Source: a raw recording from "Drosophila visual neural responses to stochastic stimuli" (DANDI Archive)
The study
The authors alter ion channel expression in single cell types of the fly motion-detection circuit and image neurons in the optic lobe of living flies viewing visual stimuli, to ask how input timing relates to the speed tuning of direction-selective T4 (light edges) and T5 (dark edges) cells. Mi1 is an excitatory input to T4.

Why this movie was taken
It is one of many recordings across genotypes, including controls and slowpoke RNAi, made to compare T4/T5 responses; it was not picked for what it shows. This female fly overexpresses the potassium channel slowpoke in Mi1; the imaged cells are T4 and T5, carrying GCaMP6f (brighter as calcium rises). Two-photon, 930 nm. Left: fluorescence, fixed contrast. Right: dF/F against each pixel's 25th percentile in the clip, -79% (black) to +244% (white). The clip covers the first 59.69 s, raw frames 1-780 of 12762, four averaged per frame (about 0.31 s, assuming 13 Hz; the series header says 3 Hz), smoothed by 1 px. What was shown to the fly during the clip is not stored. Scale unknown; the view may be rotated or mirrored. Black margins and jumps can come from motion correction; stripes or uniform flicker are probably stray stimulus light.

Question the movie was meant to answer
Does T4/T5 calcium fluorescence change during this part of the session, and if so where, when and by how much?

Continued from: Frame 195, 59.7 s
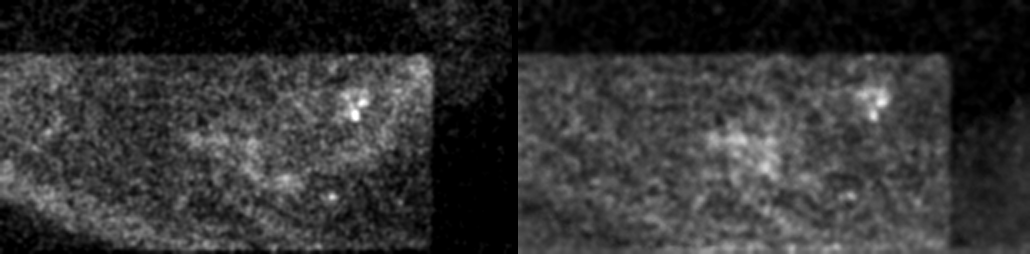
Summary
T4 and T5 cells compare neighbouring points in visual space and send direction-specific outputs to the lobula plate. T4 answers moving bright edges and T5 moving dark ones (PMC7069908). Mi1 excites T4, so extra slowpoke there could speed repolarisation and alter T4's timing; T5 does not depend on Mi1 in the same way.

For most of the minute the imaged processes stayed near resting calcium. Five brief responses interrupted this: about 11.1-13.8, 23.1-25.5, 32.9-35.7 and 45.2-47.7 s, and from 59.4 s to the end of the clip. In each, compact clusters, beaded strips and neurite-like streaks lit up in turn along a path across the neuropil, and the first four left no lasting change. The first two sweeps ran from the lower oblique band to the far border; the third and fourth ran back; the fifth began like the first.

The dark area outside the tissue brightened after the first and third sweeps and dimmed after the second and fourth, by about a fifth each time. This is probably stray screen light, so the order was probably bright edge, dark edge, then both in the opposite direction, and then a repeat. On that reading T4 dominates sweeps 1, 3 and probably 5, and T5 sweeps 2 and 4. The label itself does not separate them, and layers could not be assigned.

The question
Yes, fluorescence changes, and it most likely reports calcium. The changes are local: the lower oblique band and its inner side, the middle of the neuropil, its far border, and a streak inside the curved band. Each place is bright for a few tenths of a second, and the brightest reach the top of the scale, about +244% or more, in every response.

Three findings favour calcium over movement. Four of five other flies, controls and manipulated alike, brighten most in these windows, give or take a frame; the fifth, a Mi1-driver control, showed the light steps but no clear foci. The sweeps retrace each other's routes in reverse. The resting pattern around the bright processes generally stays as in quiet frames, and small shifts at 54-59 s produced no strong foci. The wide blank margins come with the responses, but the first, second and fourth responses start before any wide margin opens. A small depth change may add to the 59.4-59.7 s frames.

The stimulus is not stored, so edges are inferred, and one fly cannot show a slowpoke effect.

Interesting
1. One map, two directions. Sweeps 1 and 3, and 2 and 4, pass the same sites in opposite order. The same columns probably hold differently tuned T4 or T5 subtypes that each carry one direction. Order: fairly sure; subtypes: a guess. Labelling one subtype and moving edges both ways would test it.

2. Bright and dark sweeps differ in shape. The dark-edge sweeps light a long strip of the oblique band together with a streak inside the curved band; the bright-edge ones are more compact with an arc at the far border. T4 and T5 terminals may lie differently in this plane, or the edges may differ in more than polarity. Low to moderate confidence. Separate T4 and T5 labels would decide.

3. Large frame jumps repeat almost the same offsets, alternating within 0.3 s, during responses. The alignment may be misled by the bright signal, or the fly may flinch at the stimulus. Moderate confidence that most is alignment. A calcium-insensitive red label for alignment would test it.

